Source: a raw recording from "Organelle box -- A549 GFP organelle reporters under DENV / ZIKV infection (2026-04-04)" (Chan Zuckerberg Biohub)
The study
Live A549 human lung adenocarcinoma cells, each well carrying one GFP-tagged organelle marker, were imaged in 3D every 6 hours on a spinning-disk confocal, uninfected or infected with Dengue or Zika virus. The collection allows organelle markers and cell appearance to be followed over time in the three conditions, with one well per condition for this marker.

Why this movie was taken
It is one of nine fields from the uninfected control well C4, for comparison with wells C5 (Dengue) and C6 (Zika). Left panel: GFP-tagged RPL36, a marker for ribosomes, as the archive's maximum projection, which may not span the cells' whole depth; it is reduced in size and shown at gamma 0.7, and the brightest parts can saturate. Right panel: label-free phase of the same field, one plane. Scale 0.352 µm per pixel. There are only 5 frames, at 0, 6, 12, 18 and 24 h after the first frame, so cells can move, divide or detach unseen between frames. Contrast is fixed; bleaching, drift and focus are not corrected. Fields of one well may overlap and are not independent replicates. The field was not chosen for what it shows and may be uneventful.

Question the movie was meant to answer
In uninfected cells, do the distribution and brightness of GFP-tagged RPL36, and the number, shape and arrangement of the cells, change over 24 h, and if so how?

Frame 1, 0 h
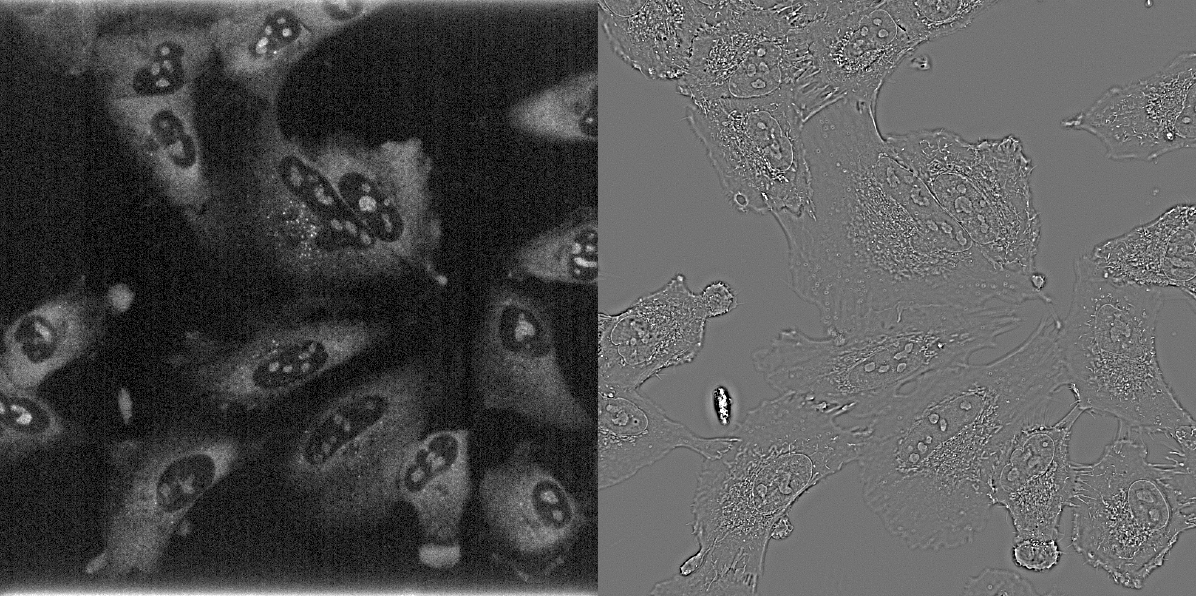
These A549 cells are making ribosomes, and tagged RPL36, a protein of the large (60S) subunit, marks both ends of that pathway. From other work, ribosomal proteins are translated in the cytoplasm, imported into the nucleus and assembled with ribosomal RNA in nucleoli; the pre-60S particles are then exported to mature and join translation. The steady state here fits that route: RPL36 is concentrated in several nucleoli per nucleus, sparse in the surrounding nucleoplasm and diffuse through the cytoplasm, as expected if free protein and particles in transit do not accumulate. The marker fades in broad, thin lamellae that phase still shows, probably because little cytoplasm lies there.

About fifteen cells, some cut by the field edge, form a loose, subconfluent layer. Most are flat and spread, some touching and others facing open substrate, and none is clearly rounded for mitosis. Several carry rounded knobs at their margins or on short stalks, perhaps retracting tails or blebs. One large cell has bright puncta beside its nucleus, possibly lysosomes holding tagged protein or autofluorescent material.

This uninfected field provides a baseline: the next 24 h will test whether nucleolar and cytoplasmic RPL36 stay balanced as cells move, grow and possibly divide, against which the Dengue and Zika wells can be compared.

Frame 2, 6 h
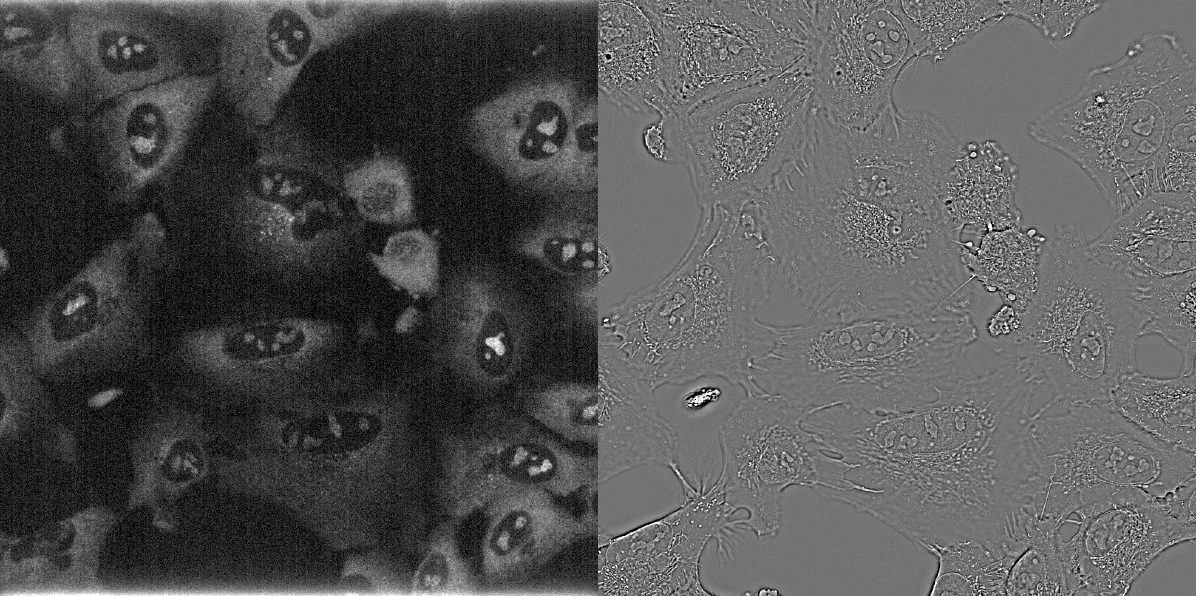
One cell has probably divided. The neighbour pressed against the large punctate cell is gone as a spread cell, and two small, compact cells of similar size lie side by side in its place, with rough, blebby surfaces. Their RPL36 is strong in the cytoplasm, as expected if the same ribosomes fill a thicker cell. Their nuclear areas are only slightly dimmer and lack distinct nucleoli. From other work, nucleoli disassemble in mitosis and reform as rRNA transcription resumes, so these look like daughters in late telophase or very early G1. Division itself fell between frames. Two shrinking, stressed cells are a weaker alternative, and cytoplasm projected over the nuclei could also mask nucleoli.

The large cell keeps its perinuclear puncta, but its nucleus now looks bent or lobed. Elsewhere, cells have moved and spread, and more occupy the lower right, probably partly by migration. Most interphase cells retain nucleolar RPL36; one nucleolus to the right of the pair is brighter and more compact, though focus could contribute.

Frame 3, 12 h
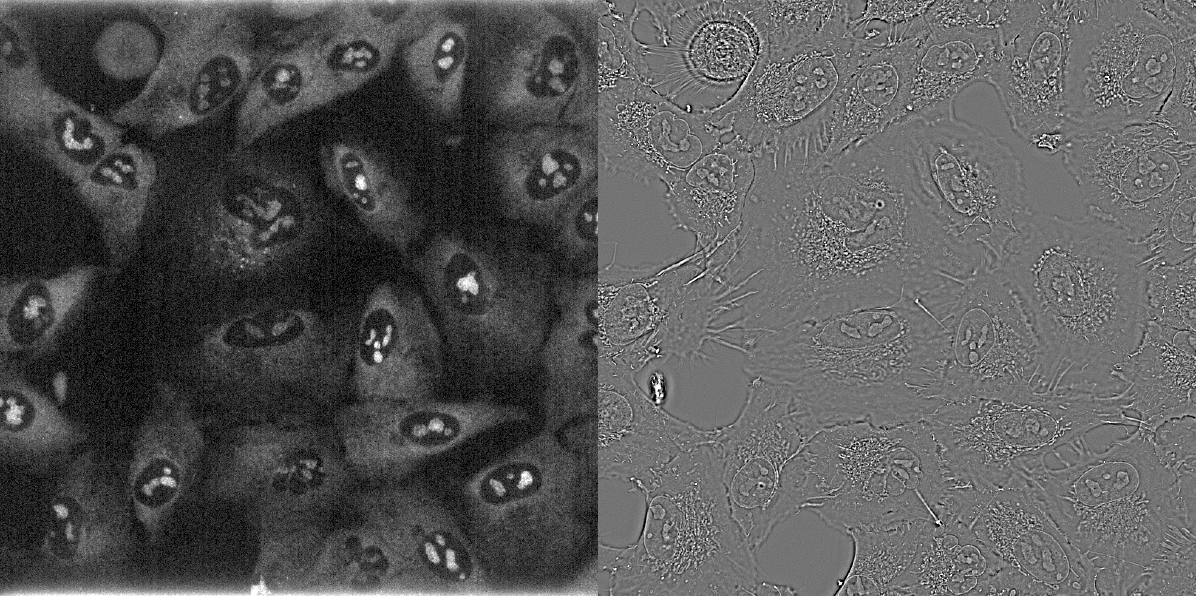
The pair beside the large punctate cell has probably completed its return to interphase. The two compact, blebby cells are gone, and two spread cells with small oval nuclei now lie nearby. Each has bright, distinct RPL36 nucleoli in dark nucleoplasm, as expected once rRNA transcription and 60S assembly resume in G1. This favours the daughter reading over dying cells, although their identity is inferred across a 6 h gap.

Another cell, at the upper left, is probably in mitosis. It has rounded up and is ringed by radiating fibres in phase, likely retraction fibres still anchoring it to the substrate. RPL36 fills it almost evenly, without nucleoli, consistent with their disassembly; chromosomes are not labelled, so the stage is unknown.

The layer is denser, through division and probably immigration. The large cell keeps its irregular nucleus and puncta. Interphase cells retain the same two RPL36 pools, but the balance has tilted: the typical nucleolus is about 1.6 times as bright as at 0 h, while cytoplasm near the nuclei has changed little. More 60S assembly or slower export could cause this, as could a shift in focus or in which cells are present, since cells vary widely and some nucleoli stay dim.

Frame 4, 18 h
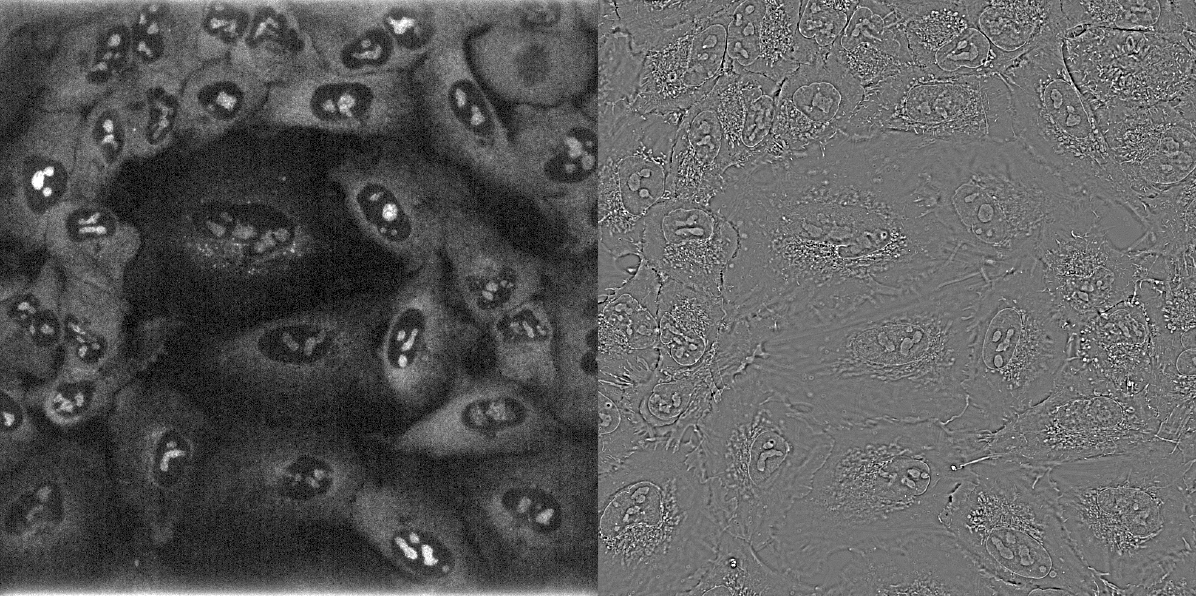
The layer has almost reached confluence, with division a likely contributor. Several small nuclei now sit in close pairs. The clearest pair lies right of centre, where one cell with a single bright, compact nucleolus stood at 12 h; its likely daughters have smaller nuclei with several nucleoli about half as bright, as expected if nucleoli reformed as small bodies that have not yet fused (in other human cells many small nucleoli form after mitosis and later merge, PMC6879204). The rounded cell at the upper left is gone, and smaller interphase cells with distinct nucleoli crowd that area. It probably divided too, but immigration prevents naming its daughters.

A new cell near the upper right is probably mitotic, although it stays broad among its neighbours: RPL36 is even through its cytoplasm, nucleoli are absent, and a dim central patch may mark chromosomes excluding ribosomes.

Cells have closed nearly all the open substrate, which was almost a third of the field at 0 h, and form tight borders on the left. The large cell stays thin and punctate; its nucleus is now elongated rather than bent, suggesting reversible deformation or rotation. Interphase RPL36 still partitions between nucleoli and cytoplasm, so denser growth has not visibly disrupted that arrangement, though this does not report how many ribosomes are made.

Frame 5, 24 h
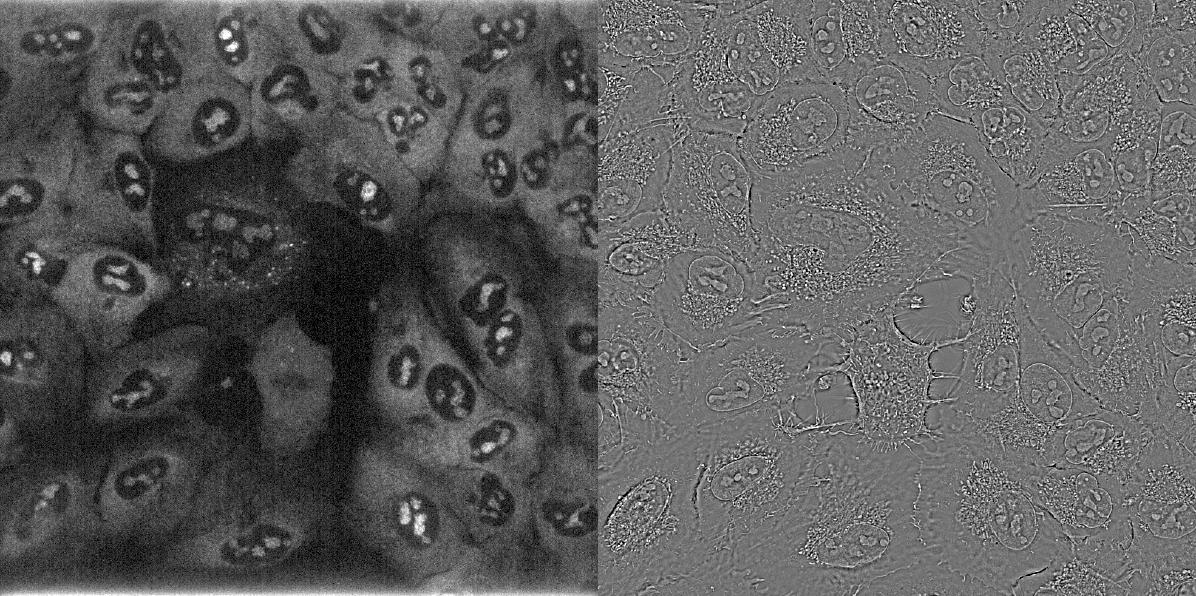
One more cell is probably in mitosis, at or near metaphase. Below and to the right of the large punctate cell, it has drawn in to a compact, angular body, leaving smooth gaps in the layer crossed by tethers, likely retraction fibres still holding it in place. RPL36 fills it evenly without nucleoli, and a dim central bar fits a chromosome plate excluding ribosomes. Stress-driven contraction would not readily explain that bar.

The probable daughters right of centre still lie together. Their nucleoli are now fewer and brighter, consistent with fusion and renewed 60S assembly. The two nuclei touch with no clear border between them, so overlapping daughters or incomplete cytokinesis are both possible. The broad, probably mitotic cell near the upper right is gone; interphase cells occupy the area, several with paired or lobed nuclei, one beside a small RPL36-poor body resembling a micronucleus. Completed division is likely, but its daughters cannot be named.

The cell above and right of the gaps keeps the bright nucleolus and small companions it had at 12 h, showing that this pattern can persist through 12 h of interphase. The large cell's puncta, clustered on one side of the nucleus at 0 h, are now spread more widely around it but not clearly more numerous, so vesicle movement suffices to explain them.

Over 24 h, the uninfected layer crowded while interphase RPL36 stayed nucleolar and cytoplasmic. Typical nucleolar brightness has fallen back toward its 0 h level; the clearest redistributions accompanied probable mitoses.

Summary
RPL36 joins pre-60S particles in nucleoli and, from other work, leaves with exported subunits for the cytoplasm. The movie shows the two pools, not the flow between them. At 0 h about 15 flat A549 cells formed an open layer with nucleolar and cytoplasmic RPL36. At 6 h two compact cells without distinct nucleoli looked like new daughters, and at 12 h two spread cells nearby had clear nucleoli, consistent with reassembly after division. A second likely division, right of centre, replaced one bright nucleolus (12 h) with several dimmer ones in two nuclei (18 h), which were fewer and brighter by 24 h. Probable mitotic cells appeared at the upper left (12 h), near the upper right (18 h) and below the large punctate cell (24 h). In each, RPL36 was nearly even and nucleoli were absent, with a dim central region in the last two. Cells had closed nearly all the open substrate by 18 h, and by 24 h a little over 40 nuclei were visible. This exceeds one doubling, so cells probably also moved into the field. Every division is inferred across 6 h gaps.

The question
Partly answered. Cell number and arrangement clearly changed: the layer became crowded, and its cells mostly smaller and more polygonal (compare 0, 12 and 24 h). RPL36 in interphase stayed nucleolar and cytoplasmic in all five frames. Its clearest redistribution was loss of nucleolar concentration in probable mitotic or newly divided cells (6, 12, 18 and 24 h). Brightness shifted modestly and did not keep rising: the typical nucleolus was about 1.6 times as bright at 12 h as at 0 h, then fell to about 1.2 times by 24 h, no longer clearly different from the start, while cytoplasm near the nuclei changed little. Different cells are being compared, their ranges overlap, and focus, cell thickness and projection all matter. One field of one well cannot establish a general trend.

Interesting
1. The large cell near the center, probably the same one throughout, stayed thin and punctate and did not visibly divide. It may be polyploid or senescent, with lysosomes holding ribosomal protein or autofluorescent material. Confidence is low to moderate. Test with DNA content, EdU, senescence-associated β-galactosidase and LAMP1 staining, plus untagged cells.

2. Nucleolar RPL36 peaked near 12 h and then declined although the layer kept getting denser, so density alone does not explain it. One cell's nucleolus roughly doubled in brightness by 6 h and stayed bright to 12 h, before its likely division; its probable daughters were dimmer, then brightened. Nucleolar RPL36 may therefore follow the cell cycle, through changing 60S assembly or export. Confidence is low. Test by measuring nucleolar-to-cytoplasmic RPL36 in full 3D stacks with a cell-cycle reporter and rRNA pulse-labelling.

3. The probable mitotic cell at 12 h was round, whereas those at 18 and 24 h were broader or angular. Crowding is an unlikely sole cause, because another field of this well has an angular, tethered, metaphase-like cell in an open layer at 0 h. Remaining adhesions or mitotic stage may matter more. Confidence is low, with few cells. Test by imaging every few minutes with labelled chromosomes at low and high density.

